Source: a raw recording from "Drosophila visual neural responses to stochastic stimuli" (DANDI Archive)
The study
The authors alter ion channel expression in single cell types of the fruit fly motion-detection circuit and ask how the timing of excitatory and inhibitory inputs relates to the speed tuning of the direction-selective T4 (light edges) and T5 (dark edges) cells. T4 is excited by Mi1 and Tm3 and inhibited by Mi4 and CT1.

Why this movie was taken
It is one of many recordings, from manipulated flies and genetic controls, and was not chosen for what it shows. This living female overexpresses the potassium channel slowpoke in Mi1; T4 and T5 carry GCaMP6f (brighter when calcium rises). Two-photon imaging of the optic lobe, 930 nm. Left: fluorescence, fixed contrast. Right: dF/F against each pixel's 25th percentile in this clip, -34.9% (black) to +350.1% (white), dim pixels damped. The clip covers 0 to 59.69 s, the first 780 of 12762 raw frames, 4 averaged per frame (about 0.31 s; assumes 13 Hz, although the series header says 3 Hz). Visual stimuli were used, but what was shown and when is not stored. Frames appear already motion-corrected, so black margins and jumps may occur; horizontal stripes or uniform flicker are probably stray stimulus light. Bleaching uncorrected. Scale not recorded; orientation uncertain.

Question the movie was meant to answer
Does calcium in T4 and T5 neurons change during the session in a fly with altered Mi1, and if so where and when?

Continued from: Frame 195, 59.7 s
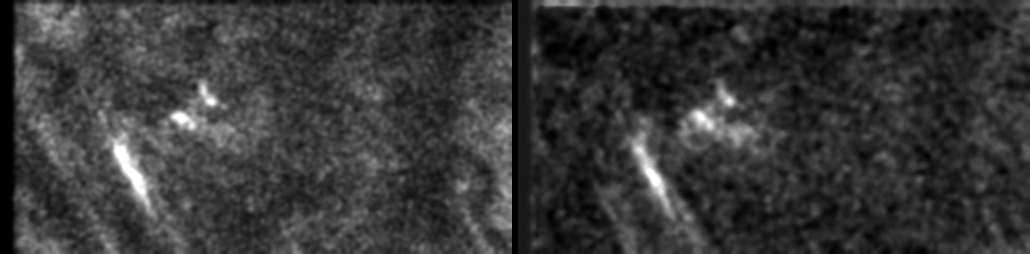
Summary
T4 and T5 are directional motion detectors, preferring moving bright and dark edges respectively (PMC7069908). T4 compares excitation from Mi1 and Tm3 with inhibition from Mi4 and CT1. Extra slowpoke in Mi1 probably alters Mi1 repolarisation and so the timing of T4 excitation.

The labelled cells rested for most of this minute, but travelling calcium responses crossed the neuropil about every 12 s. Fronts at 10.8-12.6 and 23.1-24.6 s ran toward the corner-side edge; those at 33.2-35.4 and 45.5-47.4 s ran the opposite way. A fifth, from 58.8 s, lit the same neurites in the same order as the first, 48.0 s later. Between fronts, uniform background alternated between two levels: higher at 14-22 and 37-45 s, lower at 5-8, 28-32 and 50-57 s. The difference is the same in dim and bright tissue, as stray screen light would be.

The brain moved at 0.3-2 s, and slightly during the 24, 34 and 46.5 s fronts, but far less than activity travelled. Movement alone does not give this order or repetition.

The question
Yes: calcium in T4 and T5 changes repeatedly, locally and in sequence, each front crossing the field in roughly 1.5-2 s. Fibres, arbors and swellings light up along the way and fade within a few frames. The best reading is bright edges at 12, 34 and 59 s (probably T4) and dark edges at 24 and 46.5 s (probably T5), in two opposite directions. Polarity is inferred from background, not from a stimulus record. Fronts at the same clock times occur in other flies, including Mi1-driver controls, so a shared stimulus is nearly certain. Altered Mi1 therefore did not abolish these responses. Strength and fine timing cannot be compared, because planes, retinotopic positions and contrast differ. Times assume 13 Hz; at the header's 3 Hz every interval would be about 4.3 times longer.

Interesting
1. Four sweeps, two polarities by two directions, seem to form a 48 s cycle. High confidence in the repetition, moderate in the polarity. Align the full 12762-frame recording to the stimulus log and average each sweep over cycles; separate T4 and T5 lines should split bright from dark responses.

2. Opposite directions light partly different arbors and fibres. They may be T4 and T5 subtypes projecting to different lobula plate layers, or small depth changes may select different branches. Low confidence. Image a volume with a calcium-insensitive red marker while sweeping edges in four directions.

3. Two local events belong to no front: a short process at 43.7-44.3 s and a spot peaking at 55.1 s. Both brightened in place. They could be spontaneous activity or responses to something elsewhere in the visual field. Record in darkness and ask whether they persist at the same sites.

